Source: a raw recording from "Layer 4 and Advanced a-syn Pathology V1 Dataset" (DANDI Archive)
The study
Alpha-synuclein preformed fibrils, which seed Lewy-like aggregates, were injected into mouse primary visual cortex (V1). Neuronal calcium was then imaged in vivo, in layer 4 at 3-6 months after injection and, in other mice, at an advanced stage of pathology.

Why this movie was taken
It is one of many runs collected to follow V1 activity after injection, not picked for what it shows. Live Scnn1a-Cre:GCaMP8s mouse 1270, 4 months after injection; whether it received fibrils or was a control is not stated. The run is labelled DG (session DG03), read as drifting gratings; stimulus times are not stored. Two-photon imaging of GCaMP8s, targeted mainly to layer 4 excitatory neurons; it brightens when they fire and does not label aggregates. Left: fluorescence. Right: same field, dF/F above each pixel's 30th percentile in this clip, 0% (black) to +150% (white), so falls below baseline are not shown; fine speckle is noise, embossed edges are tissue motion. The clip covers 59.6 s, raw frames 472-1071 of 1500 at 10 Hz, 4 averaged per frame (0.4 s), rigidly aligned, smoothed, fixed contrast. No scale; orientation may be rotated or mirrored.

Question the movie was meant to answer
Which cells in this field change their calcium signal during the visual stimulation run, when, and how are any changes distributed in space and time?

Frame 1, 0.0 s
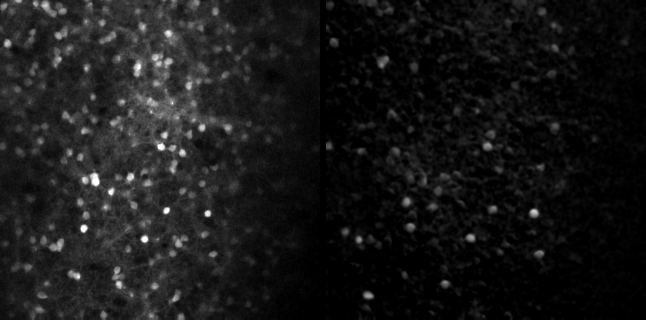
The population here is probably layer 4 excitatory neurons of mouse V1, the main cortical targets of visual input from the thalamus (dLGN). They amplify that input through recurrent connections and pass it largely to layer 2/3. When a neuron spikes, calcium enters through voltage-gated channels and GCaMP8s brightens, then dims over a fraction of a second or longer as calcium is cleared. In mouse V1, neurons preferring different grating orientations are intermixed, so a grating would be expected to recruit scattered cells rather than a patch. The experiment asks whether such activity is altered after injection; this animal's treatment is unknown, and aggregates are not visible.

At this moment the network is sparsely active. Perhaps two dozen somata stand clearly above their own baselines, spread among many quiet labelled neighbours, while the neuropil, the mesh of dendrites and axons between them, shows no broad rise. Resting brightness is a poor guide to firing: the brightest close pair of somata left of centre barely registers in dF/F, probably reflecting high indicator expression or steady calcium, whereas an isolated soma in the lower centre-right is well elevated. Dark gaps are probably vessels. One frame cannot separate stimulus-driven from spontaneous firing, or rising from decaying calcium.

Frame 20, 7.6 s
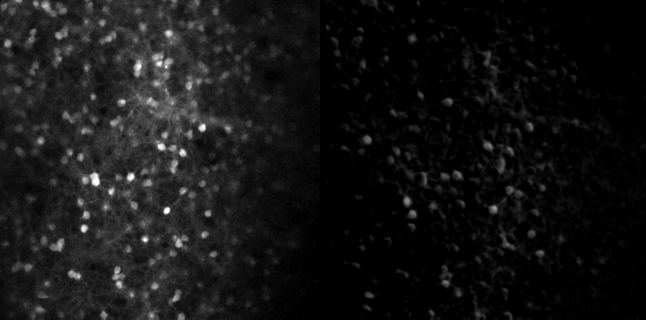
The active set turns over instead of the whole population rising and falling together. The isolated lower centre-right soma and the one down and left of it, both elevated at the start, fade within about 2-4 s. A soma near the lower left edge holds the display ceiling at 0.8-2.0 s and is largely dim by 4 s, as expected if firing stops and calcium is cleared. Others take over: a soma on the left side, above mid-height, is up by 4 s, and two in the lower half, well apart, by 5-6 s. The left one sinks almost to baseline at 6.4-7.2 s and is rising again at 7.6 s, so it probably fires in separate bouts, while the other two stay visible.

Active and quiet cells stay intermixed, with no travelling front. Successive gratings recruiting differently tuned neurons could explain this, but so could spontaneous activity. A faint field-wide dF/F rise around 0-1.2 s, gone by 2.4 s, tempers the earlier "no broad rise"; it could be shared neuropil input or a focus shift. Diffuse signal dips again across the field, lowest at 6.8 s, as if shared drive had paused, although the tissue also moved then. Crescent-shaped signals at 6.4-7.6 s are probably motion, not firing.

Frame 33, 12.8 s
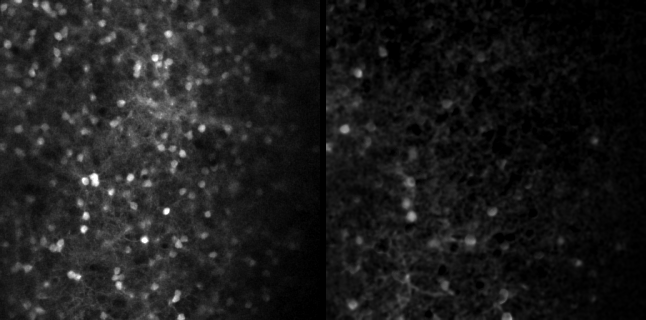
The turnover continues, and even neighbouring neurons keep separate schedules. In a close vertical pair below the bright somata left of centre, the upper cell leads at 9.2 s. By 10.4 s it has dimmed while the lower cell flares to the strongest signal nearby, holds through 12.0 s, then eases as the upper one recovers. Such closely spaced cells probably receive different inputs or have different tuning. The sustained left-side soma fades after 9.2 s, while two others near the left edge are bright by 12.0 s.

The neuropil now takes part too: a diffuse rise in the lower half is clearest around 10.4 s, and by 12.8 s a weaker mesh spans much more of the field, with many somata left as dark holes. This may be calcium in dendrites and axons whose parent cells lie elsewhere, though a focus shift could contribute, since crescents at 10.4 s betray motion. A branching process at lower left, clear at 12.8 s, is probably a dendrite with raised calcium. Whether any of this follows the gratings cannot be judged from so short a stretch without stimulus times.

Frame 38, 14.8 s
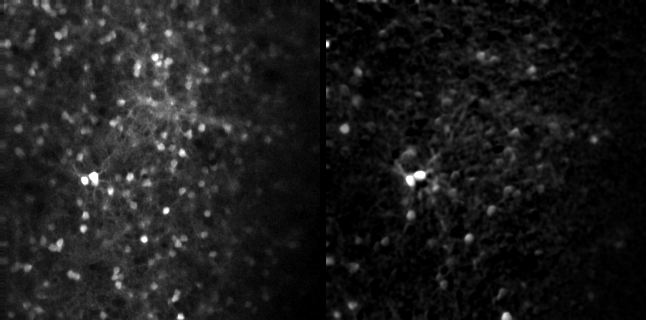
The most striking calcium event so far comes from the bright pair left of centre, and its two neurons ignite separately. The left cell is modestly elevated at 12.8 s and climbs to a strong signal by 14.4 s, as repeated spiking with calcium building up would produce. Its touching neighbour shows no rise through 14.4 s, then within 0.4 s jumps to the top of the display range, probably a burst. The lower-left-edge soma also reached that ceiling near the start, so clipping prevents ranking the two events. Shared input or a connection between them could explain the overlap, as could chance. So the first note's suggestion of steady calcium no longer fits: these cells were mostly quiet, whatever sets their high resting brightness.

Fine processes light up around the pair, toward upper left with the first cell and toward upper right once the second joins. These are probably their dendrites, with calcium raised by back-propagating spikes or synaptic input. Nearby somata change far less, so a focus shift is an unlikely cause. Elsewhere, the lower-left dendrite fades by 13.2 s; crescents at 13.2-13.6 s indicate motion.

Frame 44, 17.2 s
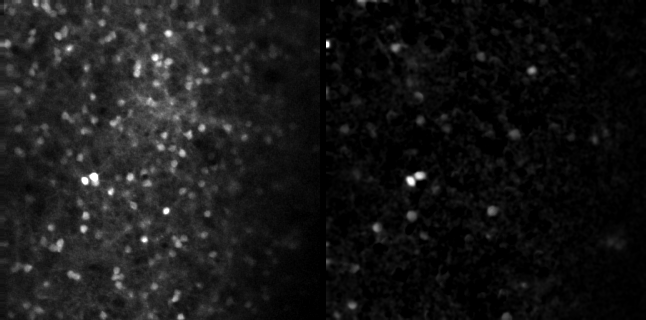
The bright pair's event now ends as unevenly as it began. Both neurons stay near the display ceiling through about 16.0 s. The later-starting right cell then dims clearly at 16.8-17.2 s, while the left remains stronger. Continued spiking probably prolonged the plateau, but clipping hides its true course. Their dendrites fade sooner: the fine processes persist to 15.6 s and are gone by 16.4 s. Thin processes clear calcium faster than somata because of their larger surface relative to volume, though a focus change could also hide them.

Elsewhere, turnover continues. The sustained soma near the left edge fades, while one at upper right brightens by 16.0 s and stays up, and others at lower left and upper left emerge by 16.8-17.2 s. A diffuse neuropil rise at 16.0 s favours the upper half, unlike the lower-half rise at 10.4 s, and is gone by 17.2 s. Shared input could cause it, but strong embossing at 15.2-16.0 s makes motion a serious alternative.

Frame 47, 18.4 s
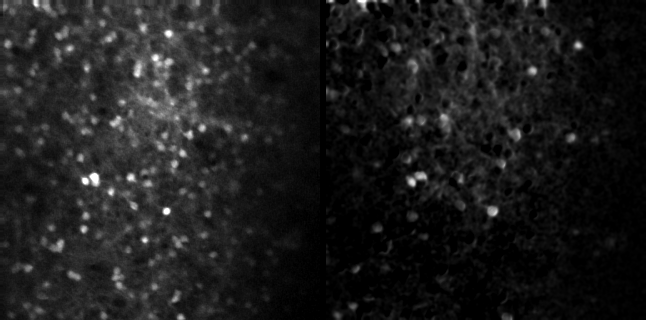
The neuropil lights up again in the upper half. After a restless moment at 17.6 s, a faint diffuse rise spreads by 18.0 s and becomes a distinct mesh at 18.4 s, with a thin vertical process near the top, probably a dendrite, and many somata left as dark holes. Shared input to dendrites and axons could explain this, and in mouse V1 generally, running or arousal can raise activity while also moving the brain. But crescents beside the holes mean somata have shifted sideways or out of focus, so part of the mesh may be displaced tissue.

Compact, rounded signals are safer evidence of firing: a soma at mid-right rises by 18.0 s, one at far upper right appears at 18.4 s, and a lower centre-right soma strengthens again. This last is one of the two lower-half cells that joined at about 5 s, a different neuron from the isolated one active at the start, which lies farther right. The upper-right soma stays active. In the bright pair, the left cell now eases too, leaving both similar, while two somata below and left of the pair fade.

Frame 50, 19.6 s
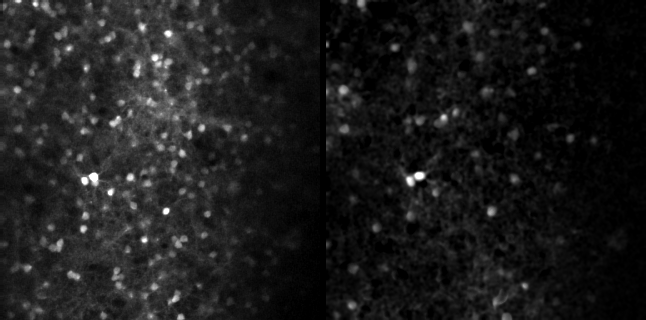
The bright pair reignites, this time nearly in step: both neurons, moderate through 18.8 s, reach or approach the display ceiling by 19.2 s and hold, with the right one slightly stronger at 19.6 s. A renewed burst driven by shared input or mutual excitation is plausible, and their fine processes reappear by 19.6 s. But the rise coincides with tissue settling after strong motion at 18.8 s, and the whole field looks sharper, so refocusing may exaggerate it. That also weakens the earlier case for faster dendritic clearance, since the processes may have slipped out of focus.

Above and slightly right of the pair, one soma flares at 18.8 s, then eases but stays active. Two near the left edge brighten by 19.2 s, with the same focus caveat, while those at far upper right and mid-right dim.

The neuropil joins across the whole field at 19.2 s, its largest rise so far, with diffuse signal about 8% above the step before. By 19.6 s it has fallen by nearly half in the upper half but hardly at all in the lower half. So uneven a decline fits input withdrawing from one region first, although the return to focus probably added to the rise.

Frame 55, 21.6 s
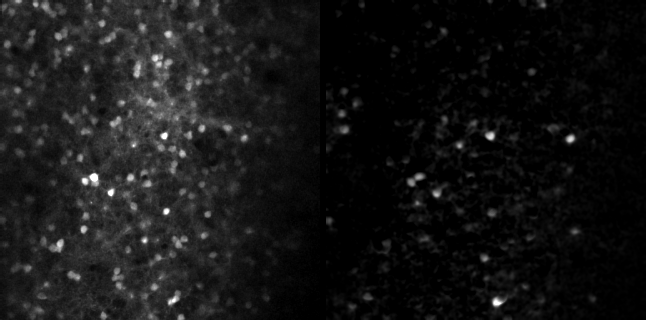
The pair left of centre now winds down together while a new burst starts far from it. Both of its neurons hold near the ceiling until 20.0 s, then dim in parallel through 21.6 s, as expected if firing tapers and calcium is cleared.

Near the bottom edge, a neuron with only a faint process lit at 19.6 s jumps to the display ceiling by 20.0 s, probably a burst. Fine branches radiate from it, likely its dendrites invaded by back-propagating spikes. They largely fade by 21.2 s while the soma stays bright, which again hints at faster dendritic clearance, although faint processes are also the first to be lost when focus shifts. A soma just above rises with it but eases sooner.

Separate neurons then join: one right of centre, another farther right and one just below the pair climb over 20.4-21.2 s and stay up. The scattered handover continues. Diffuse neuropil signal shifts to the lower half around 20.0-20.4 s, then weakens; residual crescents leave motion possible.

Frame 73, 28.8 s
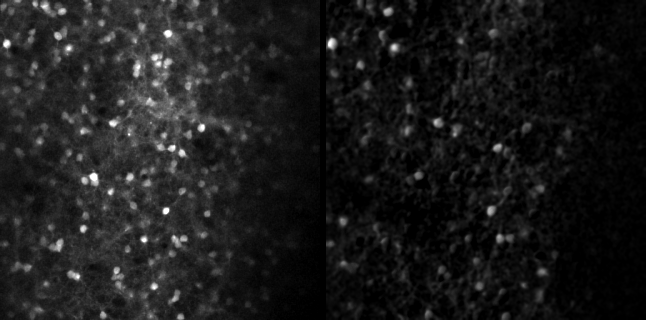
Two neurons in the lower half, below and right of centre, fire a burst together. Little raised at 22.0 s, both jump nearly to the display ceiling within one step at 22.4 s, then fade over 4-5 s. That is slow enough to suggest continued spiking along with calcium clearance. The tissue moved only afterward, at 22.8 s, so motion did not produce the jump. The neurons active at 21.6 s decline.

Within the bright pair, only the right cell surges again, peaking near 25.2 s while its neighbour stays modest. Their near-synchrony at 19.2 s was therefore not a fixed coupling.

Activity next appears at upper left: two somata are up by 25.2 s, a third strengthens by 27.6 s, and all stay raised at 28.8 s. The lower centre-right soma also builds gradually. Neuropil is quiet at 26.4-27.6 s. At 28.8 s a diffuse mesh returns in one step and more somata join, including the left neighbour of one burst cell. The field hardly shifts over that step, so shared input explains the change better than motion does, although depth changes cannot be excluded.

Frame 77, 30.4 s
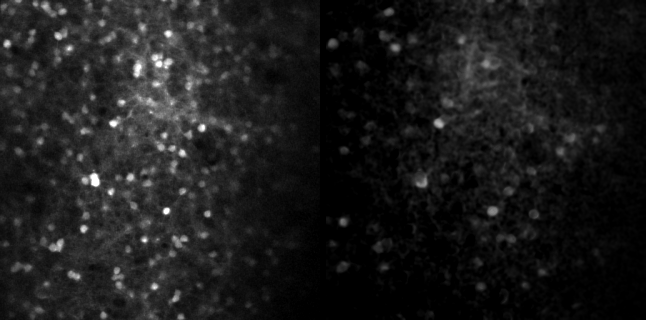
The neuropil of the upper centre becomes active, probably as shared synaptic input raises calcium in many fine dendrites and axons at once. The field is nearly quiet between cells at 29.2 s. A diffuse rise then starts at 29.6 s, spreads toward the right by 30.0 s and strengthens by 30.4 s, while the lower left stays dark. The field barely moves while this signal starts to grow, so lateral motion explains it poorly, although a focus change remains possible. It favours the densest labelled neuropil.

The somata do not follow as a group. A central neuron peaks at 29.2 s and is nearly lost by 30.4 s, while one to its upper left stays bright, with a thin process, probably a dendrite, emerging by 30.4 s. A few cells in the upper centre and on the right join in, and those at upper left ease. A third neuron, touching the lower side of the bright pair's right cell and silent through the pair's bursts, begins to rise at 30.0 s. Its cup-shaped signal at 30.4 s suggests some displacement as well as firing.

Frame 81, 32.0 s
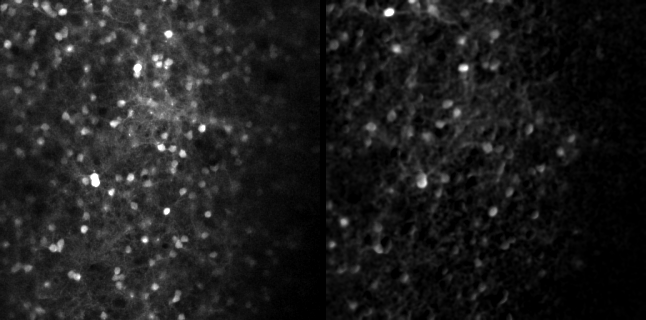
Firing in the upper half now outlasts the diffuse neuropil rise. That rise persists at 30.8 s but collapses by 31.2 s, as brief shared input might end. However, strong embossing at 30.8 s and its clearing at 31.2 s weaken the earlier case against motion, and a focus change could explain part of the rise.

A neuron in the upper centre provides firmer evidence of firing. Barely distinct from the mesh at 30.4 s, it brightens sharply by 30.8 s and stays high through 32.0 s despite the shifting background, probably through repeated spiking. Its touching lower neighbour remains much weaker, while the cluster just to its right flares at 30.8 s and then fades. A neuron near the upper-left edge builds to the display ceiling, with fine processes, probably dendrites, visible by 32.0 s.

The lower centre-right soma holds its level. Below the bright pair's right cell, the third neuron stays raised once the tissue settles at 31.2 s, so it is probably firing; the right cell above it is moderately active too. A wider mesh and more somata appear at 32.0 s, but renewed embossing leaves their recruitment uncertain.

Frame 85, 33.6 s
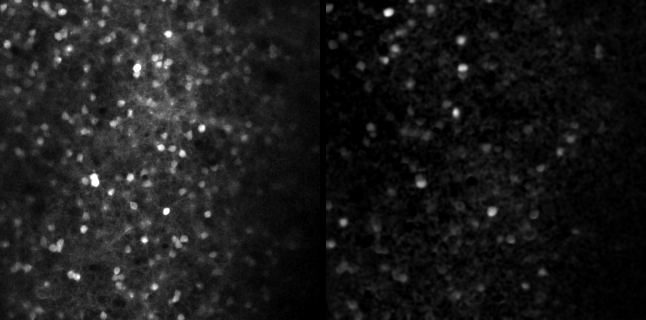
The upper half narrows from a broad, diffuse rise to a few separately firing neurons. The neuropil signal declines gradually from its 32.0 s level rather than switching off, and a faint haze still covers much of the field at 33.6 s, so some shared input probably continues. The mesh looks coarser at 32.8 s only because the tissue shifts again.

The clearest new event is at upper left, where a neuron not distinct at 32.4 s is strongly lit by 32.8 s, then declines, as after a brief burst. Its close neighbour is already active and barely changes. The jump falls during motion, but its compact signal outlasts the embossing. Two other somata, one above the sustained upper-centre neuron and one below it, strengthen by 32.8 s and remain elevated, suggesting continued firing. The sustained neuron stays bright while its touching neighbour remains faint, and the lower centre-right soma strengthens.

The neuron near the upper-left edge holds near the ceiling as its fine processes fade. The third neuron, below the bright pair's right cell, peaks at 32.8 s and eases as the right cell itself dims, so these touching neighbours also keep their own courses.

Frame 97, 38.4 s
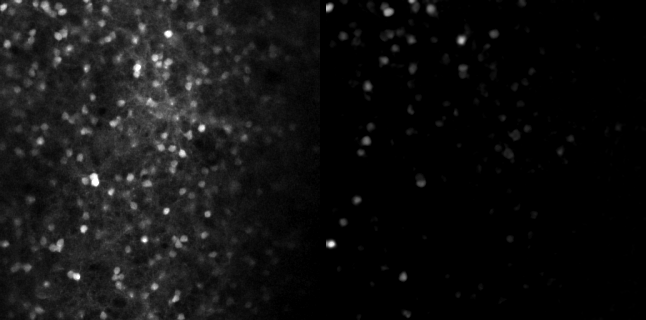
Activity passes from the upper centre to the left side, where neighbouring neurons now fire together instead of on separate schedules. The sustained upper-centre neuron fades to the level of its touching neighbour by 36.0 s, and the soma below it and the lower centre-right one also decline, while the soma above it stays bright.

On the left, one neuron is up by 36.0 s. A small cluster below it, only a faint haze then, brightens sharply at 36.4-36.8 s within a local neuropil glow. The somata decay more slowly than the glow and remain visible at 38.4 s. Shared input or local recurrent excitation could recruit such a group, and the field shifts too little here for motion to explain it. Near the lower-left edge, another neuron reaches the ceiling by 36.8-37.6 s and holds. A soma at lower left brightens with a fine process, probably a dendrite, which is gone by 38.4 s.

Shared neuropil activity twice switches off abruptly. Diffuse signal falls by about 12% at 34.4 s, climbs back by 36.8 s, then falls by about 16% in one step at 38.4 s. Neither fall comes with lateral movement, and somata lose proportionally less than the neuropil, so withdrawal of widespread input is more likely than displacement or a simple change in brightness.

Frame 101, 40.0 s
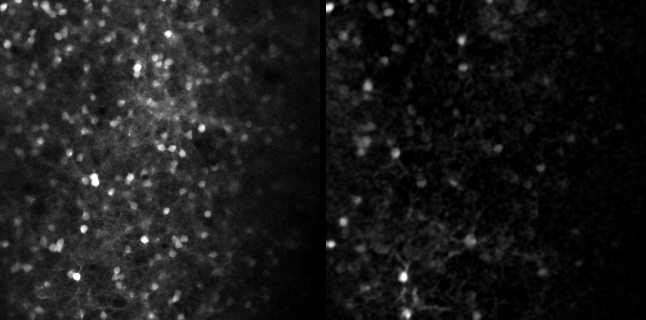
Firing now shifts to the lower left, where several neurons burst almost together after a quiet spell. Somatic activity elsewhere keeps decaying through 38.8 s, then embossing at 39.2 s shows the brain moving. By 40.0 s, as the tissue settles, a lower-left neuron that was only modestly elevated jumps to the display ceiling within 0.4 s. A forked process rises from it, probably a dendrite with calcium raised by back-propagating spikes or synaptic input. Another neuron near the bottom edge and one to the right also light up with branches, while one above and left of the bright pair, already emerging at 39.6 s, strengthens.

The neuropil around these cells glows too, so shared input or local recurrent excitation could recruit them. Refocusing may sharpen the branches, but would not readily explain such a large, selective somatic jump: the third neuron below the bright pair's right cell dims over the same step, and the long-sustained neuron at the lower-left edge barely changes.

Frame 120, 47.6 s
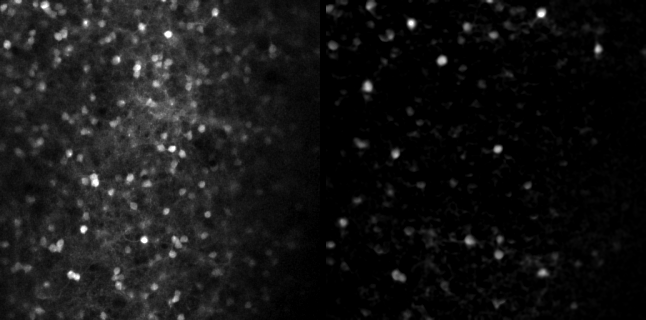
The lower-left burst outlasts its dendrites, and strong firing then passes to the centre and the top of the field. The lower-left neuron stays near the ceiling through 45.2 s, probably by continued spiking, while its forked process is gone by 41.2 s. It dims at 46.4 s, and by 47.6 s it and its touching neighbour are similarly modest.

A neuron in the upper centre peaks around 41.2-42.4 s and then fades. One near the centre, weak at 42.4 s, reaches the ceiling by 44.0 s, holds to 45.2 s and declines, while its neighbours stay quiet. Two close to the top peak together at 44.8-45.2 s. The left cluster fires again as a group, with a local glow by 45.2 s, which supports shared drive or recurrent excitation.

Lower-half neuropil glows at 42.4-44.0 s. At 46.4 s several well-separated somata across the upper half rise within the same step. Strong embossing marks movement then, but they remain compact and bright at 47.6 s against quiet neuropil. Such a scattered set is probably firing to a shared drive, although a focus change may contribute.

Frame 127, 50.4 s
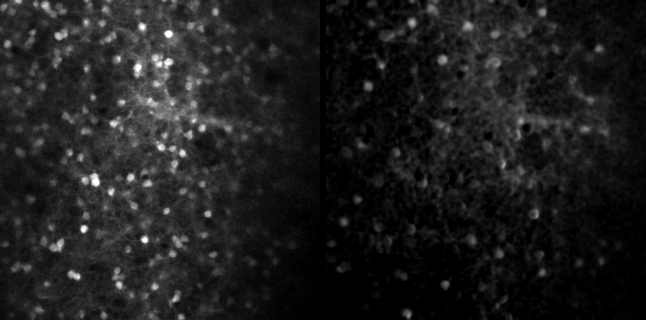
The upper-half neurons finish firing and calm down on their own schedules, then the neuropil switches on almost at once. Several compact somata stay bright through the strong movement at 48.4 s and are still clear at 48.8 s, which weakens the earlier focus caveat and supports real firing. They are dimmer by 49.6 s; the one right of centre fades steadily and is lost in the mesh by 50.4 s, as expected when spiking stops and calcium is cleared.

The neuropil, quiet at 49.6 s, rises faintly in the upper centre and right at 50.0 s, then strongly by 50.4 s. It again favours the densest neuropil, including a band running right along the edge of a dark gap, as at 30 s. Recurrence there fits a shared volley of input, perhaps linked to arousal or a stimulus. But some somata show one-sided rims and sharp dark holes, so movement or defocus probably adds to it. Few somata clearly join, so quiet cell bodies could also account for some holes.

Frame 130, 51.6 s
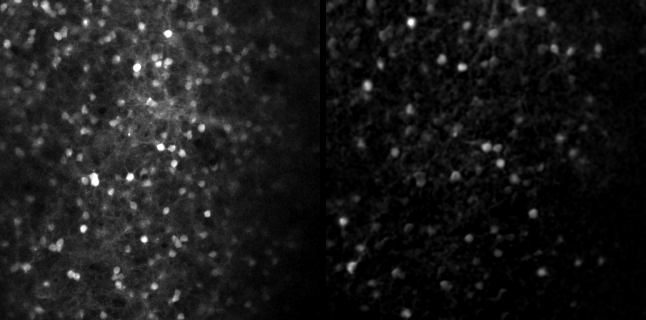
The neuropil surge ends within about a second, but this time it leaves a local group of firing neurons. The mesh widens and strengthens at 50.8 s, then collapses by 51.2 s along with the band beside the dark gap. Brief shared input could do this, but strong embossing comes and goes with it, so displacement probably contributes.

Just right of centre, a neuron showing only a one-sided rim at 50.4 s reaches the display ceiling at 50.8 s, then dims through 51.6 s, as after a short burst. Two close neighbours above it join, the left one first and the right one distinct by 51.2 s. A thin process beside the left one, probably a dendrite, persists to 51.6 s. An upper-centre neuron also jumps at 50.8 s and stays bright after the tissue settles. This revises the last note's "few somata clearly join": several followed within a second, consistent with shared drive or local recurrent excitation.

By 51.6 s, firing extends to somata near the upper-left and lower-left edges and at upper right.

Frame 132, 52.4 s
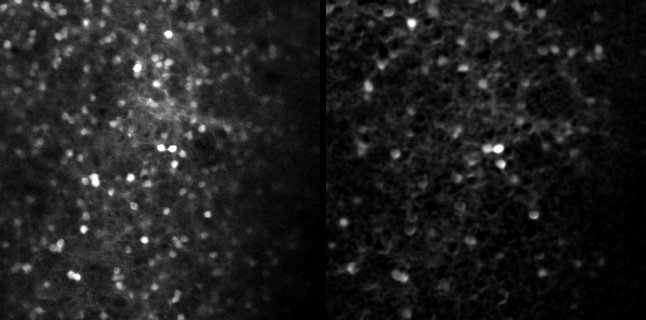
The local group just right of centre keeps firing, with the lead passing between its members. The right-hand neuron of the upper two, only modestly elevated at 51.6 s, jumps to the display ceiling by 52.0 s and holds there at 52.4 s, probably in a burst. Its left neighbour stays moderately bright, and the neuron below, which led at 50.8 s, brightens again by 52.4 s. Staggered peaks among such close cells fit shared drive or recurrent excitation shaped by each cell's own inputs and threshold.

A touching pair at lower left also rises through both steps, and an upper-centre soma emerges by 52.0 s and strengthens.

Neuropil begins to glow at 52.0 s in its densest upper-centre region and at lower left, while somata are still round and little embossed, so real input probably contributes. The broader mesh at 52.4 s comes with dark holes and one-sided rims, so motion probably inflates it, and perhaps the lower neuron's recovery too.

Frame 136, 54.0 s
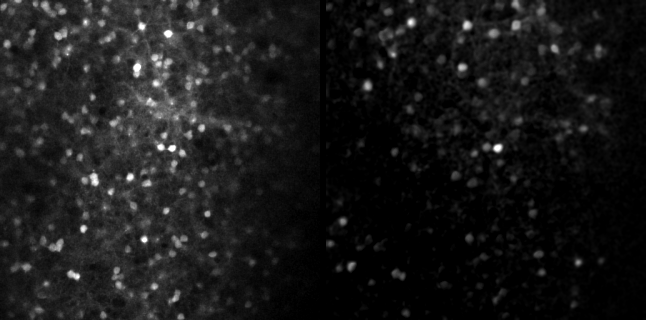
Shared input to the lower half now appears to withdraw, while firing continues in single cells and shifts toward the top of the field. The neuropil glow is still there at 52.8-53.2 s after the embossing has cleared, so real dendritic and axonal calcium probably contributed to it, more than the last note could claim. It then drains away from the lower half, which is nearly dark by 54.0 s, but lingers faintly in the upper half. A slow focus change could add to this loss.

In the group right of centre, the right-hand neuron stays at the ceiling throughout, probably by continued spiking, although clipping hides any early decline. Its left neighbour and the neuron below fade over about 1.5 s, as does the touching pair at lower left.

Near the top, a local glow appears at 53.6 s, and by 54.0 s two well-separated somata stand out strongly, with thin processes nearby, probably dendrites. Their compact shapes in settled tissue favour newly started firing, perhaps from shared local drive.

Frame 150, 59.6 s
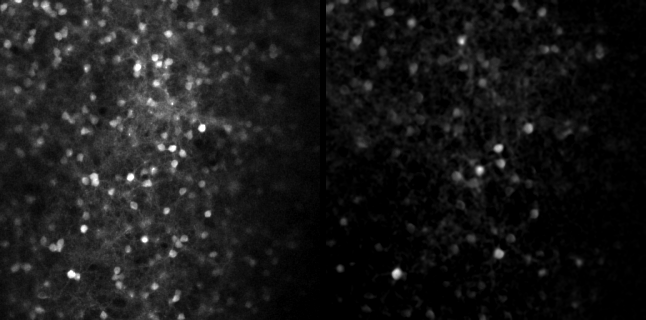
Firing persists right of centre and also breaks out elsewhere, while the two neurons near the top dim to roughly half by 56.0 s. The long-active right-hand neuron is at the ceiling again at 56.0-57.6 s. Its dip starts at 54.4 s, with a field-wide fall in diffuse signal and no lateral shift, so a pause in drive is likelier than displacement. Below and left of it, a neuron bright at 54.8-56.0 s eases and then recovers by 59.6 s, probably with renewed spiking. One beside the dark gap stays active from 54.8 s onward.

At lower left, one cell of the touching pair reaches the ceiling by 56.0 s with a fine process, probably a dendrite, while its partner stays weak, so the coupling is loose. Others at lower left and one at the top edge also burst between 54.8 and 57.6 s.

Neuropil glows at 56.8 s, nearly vanishes by 58.8 s, then returns by 59.6 s. No lateral movement accompanies the dip, so withdrawn input is likely, although depth or brightness changes remain possible.

Over the minute, somatic activity is scattered and sometimes locally grouped. Diffuse signal, however, tends to rise about every 4 s, so part of the neuropil input probably follows a repeating stimulus. In layer 2/3, neuropil follows gratings more reliably than nearby cells do (PMC5519560).

